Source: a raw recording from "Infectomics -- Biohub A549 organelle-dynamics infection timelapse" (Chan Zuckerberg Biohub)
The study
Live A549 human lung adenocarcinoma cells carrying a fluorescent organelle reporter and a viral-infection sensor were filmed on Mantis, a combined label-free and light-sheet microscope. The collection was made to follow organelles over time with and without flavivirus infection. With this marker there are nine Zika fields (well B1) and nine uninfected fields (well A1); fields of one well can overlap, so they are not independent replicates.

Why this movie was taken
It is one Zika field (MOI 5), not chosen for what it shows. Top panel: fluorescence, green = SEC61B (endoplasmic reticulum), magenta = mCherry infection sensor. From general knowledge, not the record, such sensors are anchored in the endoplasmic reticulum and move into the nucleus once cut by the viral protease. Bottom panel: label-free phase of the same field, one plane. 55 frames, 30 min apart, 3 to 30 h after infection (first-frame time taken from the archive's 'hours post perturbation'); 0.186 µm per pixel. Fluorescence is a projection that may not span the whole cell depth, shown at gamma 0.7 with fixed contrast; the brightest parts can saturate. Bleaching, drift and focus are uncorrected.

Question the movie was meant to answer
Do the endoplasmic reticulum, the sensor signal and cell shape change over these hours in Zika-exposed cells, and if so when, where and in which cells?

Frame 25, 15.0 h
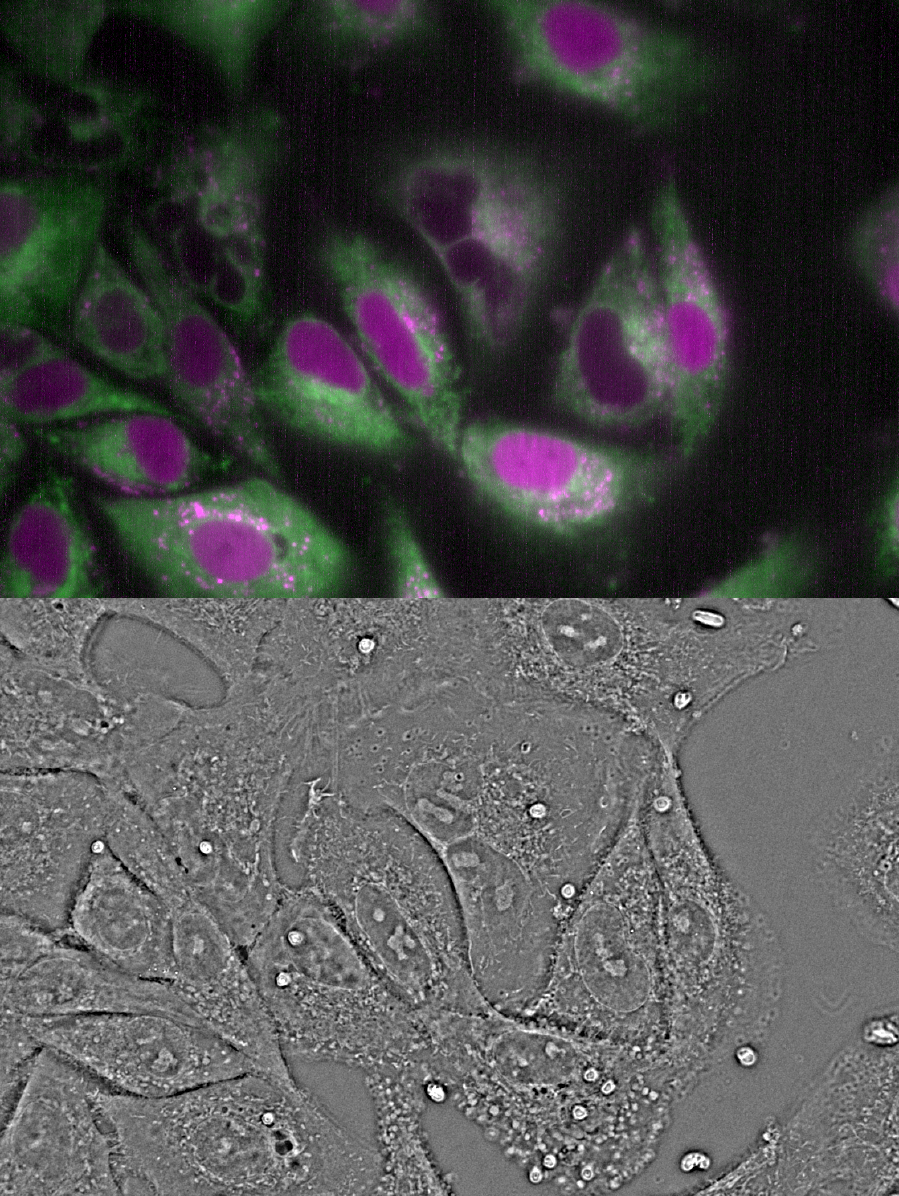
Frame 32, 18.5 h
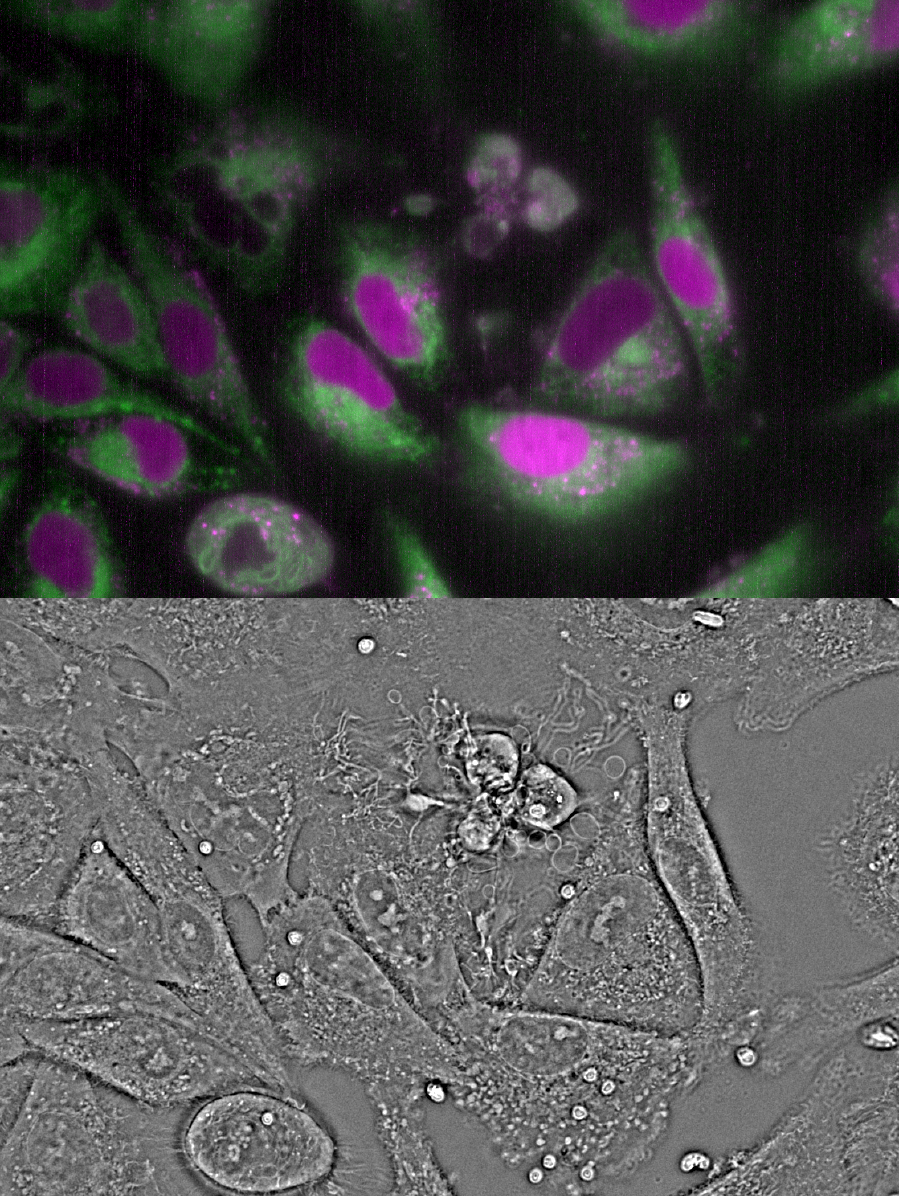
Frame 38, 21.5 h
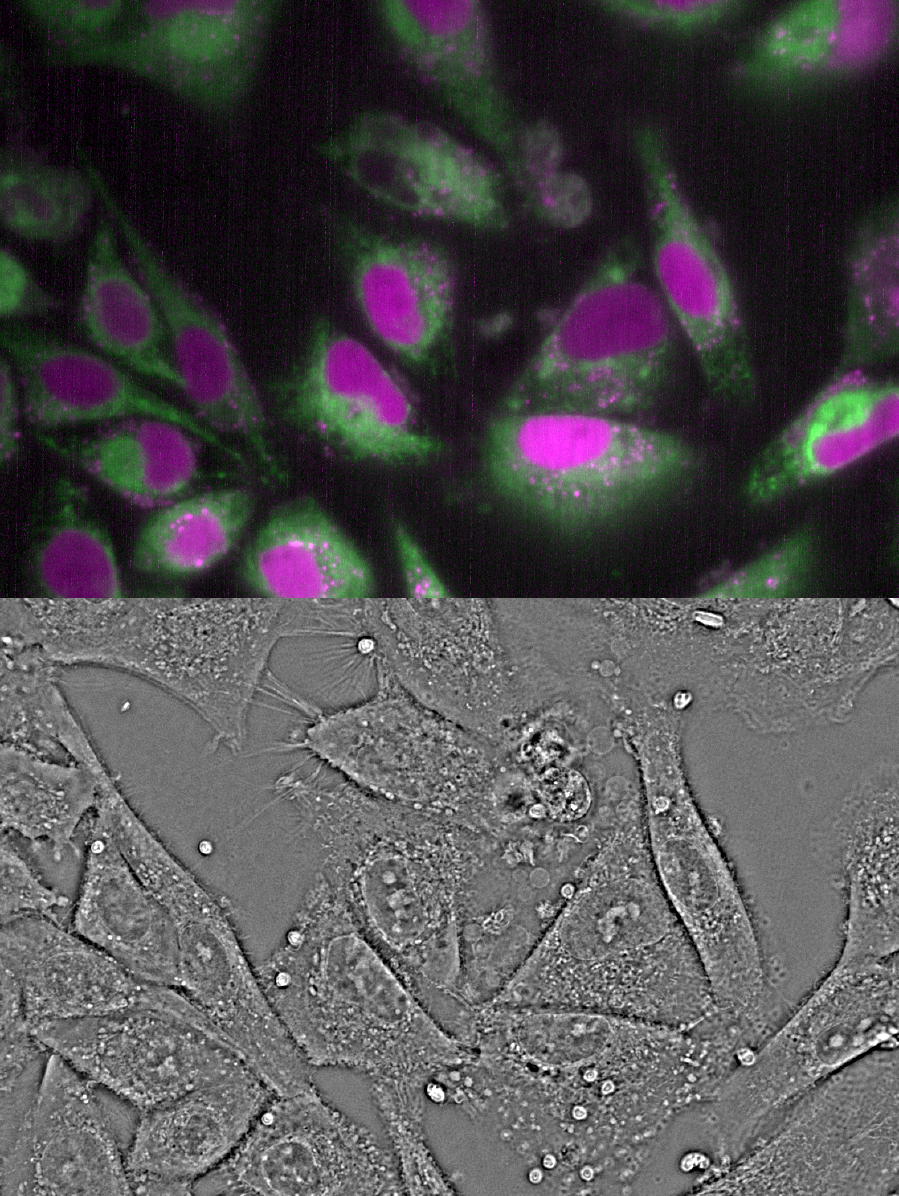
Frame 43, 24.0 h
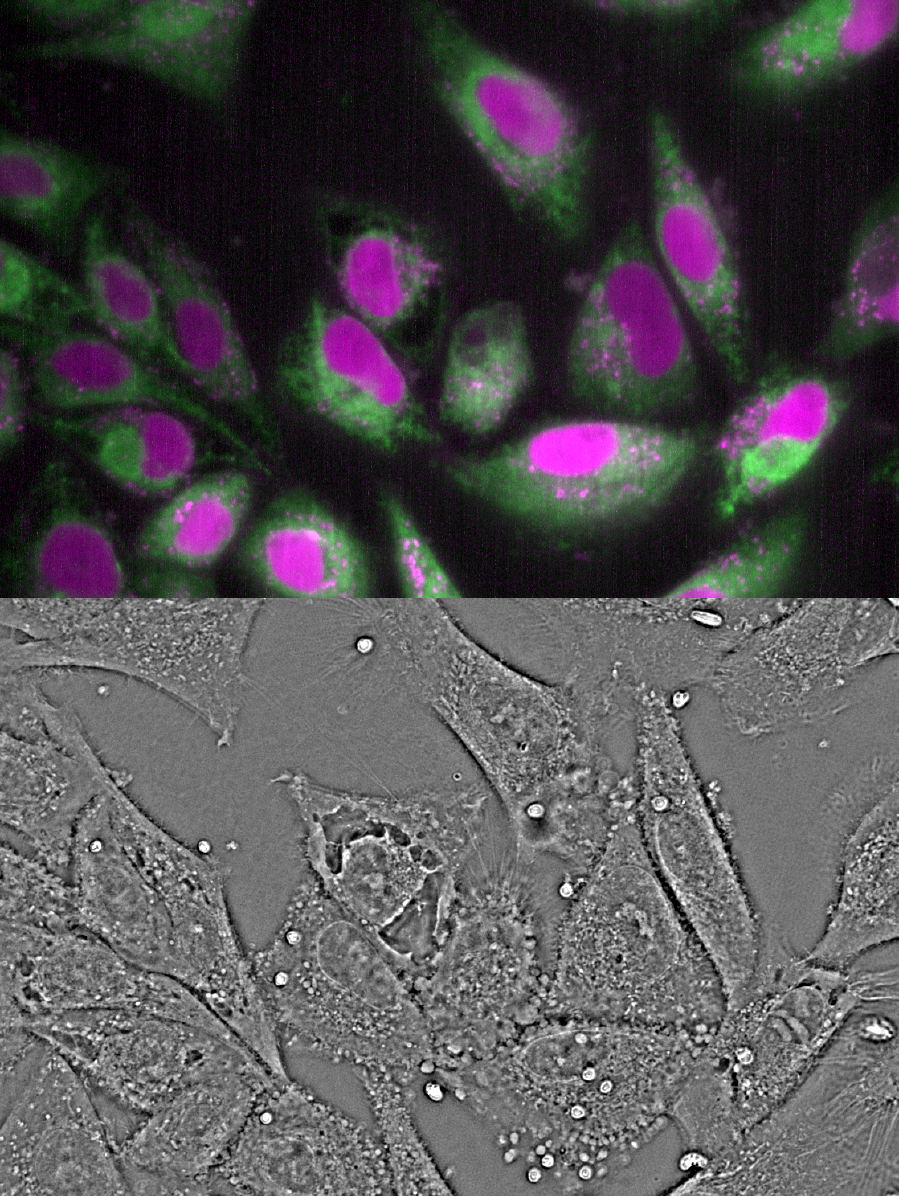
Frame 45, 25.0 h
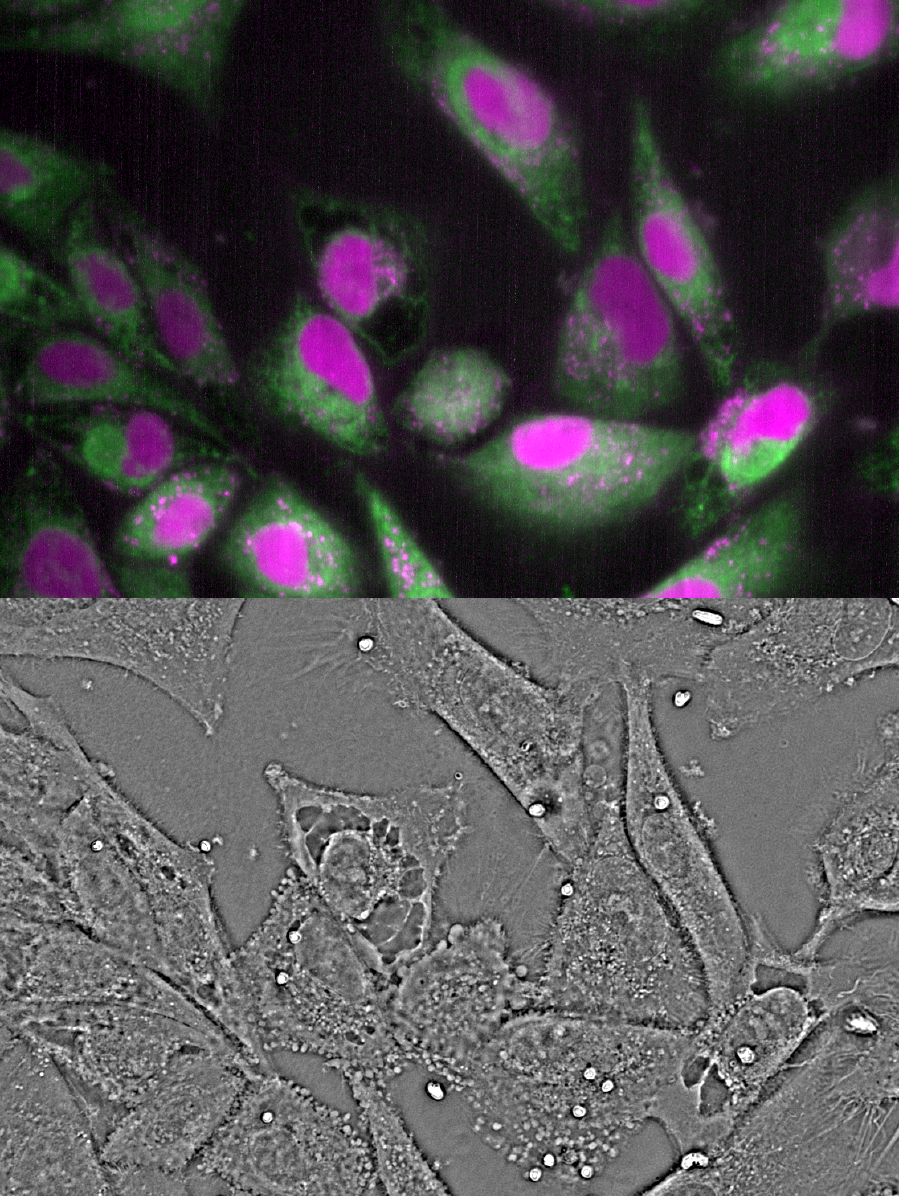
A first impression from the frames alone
A reversible juxtanuclear ER body appears as nuclear sensor rises, disperses, and is followed by death without large vacuoles. Seen: a compact SEC61B body with a paler centre appears in the nuclear notch at about 15.5-16.5 h, as this late cell begins its nuclear sensor rise. It persists to about 20.5 h and is gone by 21.0-21.5 h, when the nucleus is smooth and no longer notched. Nuclear mCherry stays, and the cell blebs apart between 25.0 and 25.5 h. Inference: this could be a viral replication compartment or ER whorl with a life of about 5 h, whose loss marks a later infection stage or failed ER adaptation. The notch existed before the body, so centrosomal crowding and cell turning remain possible.

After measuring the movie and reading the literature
A Zika-exposed cell's ER clump breaks up
In one Zika-exposed lung cell, a dense clump of endoplasmic reticulum beside the nucleus held for about five hours, then broke into scattered dots within about an hour with little loss of material, about four hours before the cell blebbed apart; a second cell lost its clump more slowly, and four of seven followed kept theirs.

In Zika infection the endoplasmic reticulum is gathered beside the nucleus, where the virus copies itself. In one cell such a gathering appears to come and go. Three limits come first: nothing here marks virus RNA or protein, the cause of break-up is untested, and an automatic count of compact bodies did not separate Zika from uninfected fields (12 of 194 against 5 of 131 measurements).

The observation is real. SEC61B crowds into the nuclear notch from about 13 h and is a compact body by 15.5-16.5 h, about four times the perinuclear median from 17 to 20 h. The sensor enters the nucleus over the same hours (nucleus/cytoplasm 0.47 at 12 h, 1.1 at 17 h, 2.2 at 22.5 h). Between 20.5 and 21.5 h the bright area falls from 36 to 6 um2 and one object becomes five or six foci, some across the nucleus. The movie is a projection that may miss part of the cell, so the body could have left it. That should have cost about 22% of the cell's signal; the change to 22.0 h was -5% to +8% over varied outlines, though the total falls 8-21% at 22.5 h. Sharpness and a neighbouring body's peak were stable. The cell is intact at 25.0 h and blebbed at 25.5 h, without large vacuoles. The notch returns by 22 h, so nuclear shape does not follow the body.

Of seven bodies followed closely in three Zika fields, chosen by eye, two were lost, four lasted to 30 h and one was unclear. The second lost body, in B_1_001000, broke into pieces and thinned slowly: area above a fixed level was 70 um2 at 20.5 h, 42 at 23.5 h, 20 at 25.5 h and 0 at 28.5 h, while field sharpness did not fall; that cell has shrunk by 30 h. Three uninfected cells viewed closely had broad juxtanuclear ER that did not break into foci.

I infer that the body is the known flavivirus perinuclear ER compartment. Its formation is published: clusters grow, merge and converge (PMC10754076), and perinuclear ER rises with a nuclear sensor in dengue (PMC9640912). The former says division was rarely recorded and infers an irreversible trend. What is left as new is one rapid and one slow loss of an established body. Release of ordinary crowded ER in a reshaping cell is the main rival. Scoring body loss and death across all nine fields, with a viral marker and a centrosome marker, would decide.

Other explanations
1. Body left the projected depth or focus (about 12%): for, the projection may not span the cell, the nucleus was turning, and the total falls at 22.5 h; against, total kept to 22.0 h when a 22% loss was expected, new satellite foci, stable sharpness.
2. Ordinary centrosome-side ER crowding, shaped by the notch and released as the cell reshaped (about 20%): for, the notch predates the body, uninfected cells with notched or kidney-shaped nuclei show broad bright juxtanuclear ER that later spreads (3 cells viewed closely), and the automatic count did not separate conditions; against, in those 3 it was broad and reticular, without nuclear sensor, and did not break into round foci.
3. An early pre-death ER change, independent of any virus compartment (about 20% as cause of the break-up): for, death follows; against, outline, nucleus and phase texture look intact for those 4 h.
4. ER whorl or reporter-driven aggregate (about 10%): not excluded without EM.
5. Repeated frames, saturation or bleaching: rejected; none repeated, peak 0.67 of scale, and the drop takes 30-60 min while a neighbouring body stays.
Rivals 2-4 answer different questions from rival 1 and the figures do not sum to one.

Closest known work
Nearest, opened in parts: PMC10754076. Live SIM of an ER marker in Zika-infected HeLa: clusters arise at many sites, grow, merge and converge on a perinuclear compartment, about 16-28 hpi. Same: a perinuclear ER body. Differs: they report that division was 'rarely recorded' (not never) and infer an 'irreversible trend' of centralization; most small early clusters disappear as the central one forms. Left as new: one established perinuclear body breaking into foci in A549, before death.
PMC9640912, opened in parts: dual reporter in dengue; perinuclear ER signal rises with nuclear sensor over 20 h. Same: coupling to sensor. Differs: no loss described in the passages read.
PMC7708840 and PMC5915449 (abstracts only): dense Zika tubular matrices; progressive perinuclear factory with convoluted membranes.
PMC11915877 (abstract only): Japanese encephalitis virus NS1 concentrates perinuclear ER.
PMC5850402 (abstract only): live Zika reporter system.

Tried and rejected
First automatic nuclear tracking lost the cell and was replaced by hand-seeded segmentation. The automatic compact-body count did not separate conditions (12 of 194 against 5 of 131) and is reported as evidence against specificity, with the caveat that it missed bodies visible by eye. A fixed-box bright-area measure was contaminated at 22.5-23.5 h by a bright cell moving in; hand outlines were used, then varied. The idea that bodies are generally lost before death is rejected: 4 of 7 lasted to 30 h.

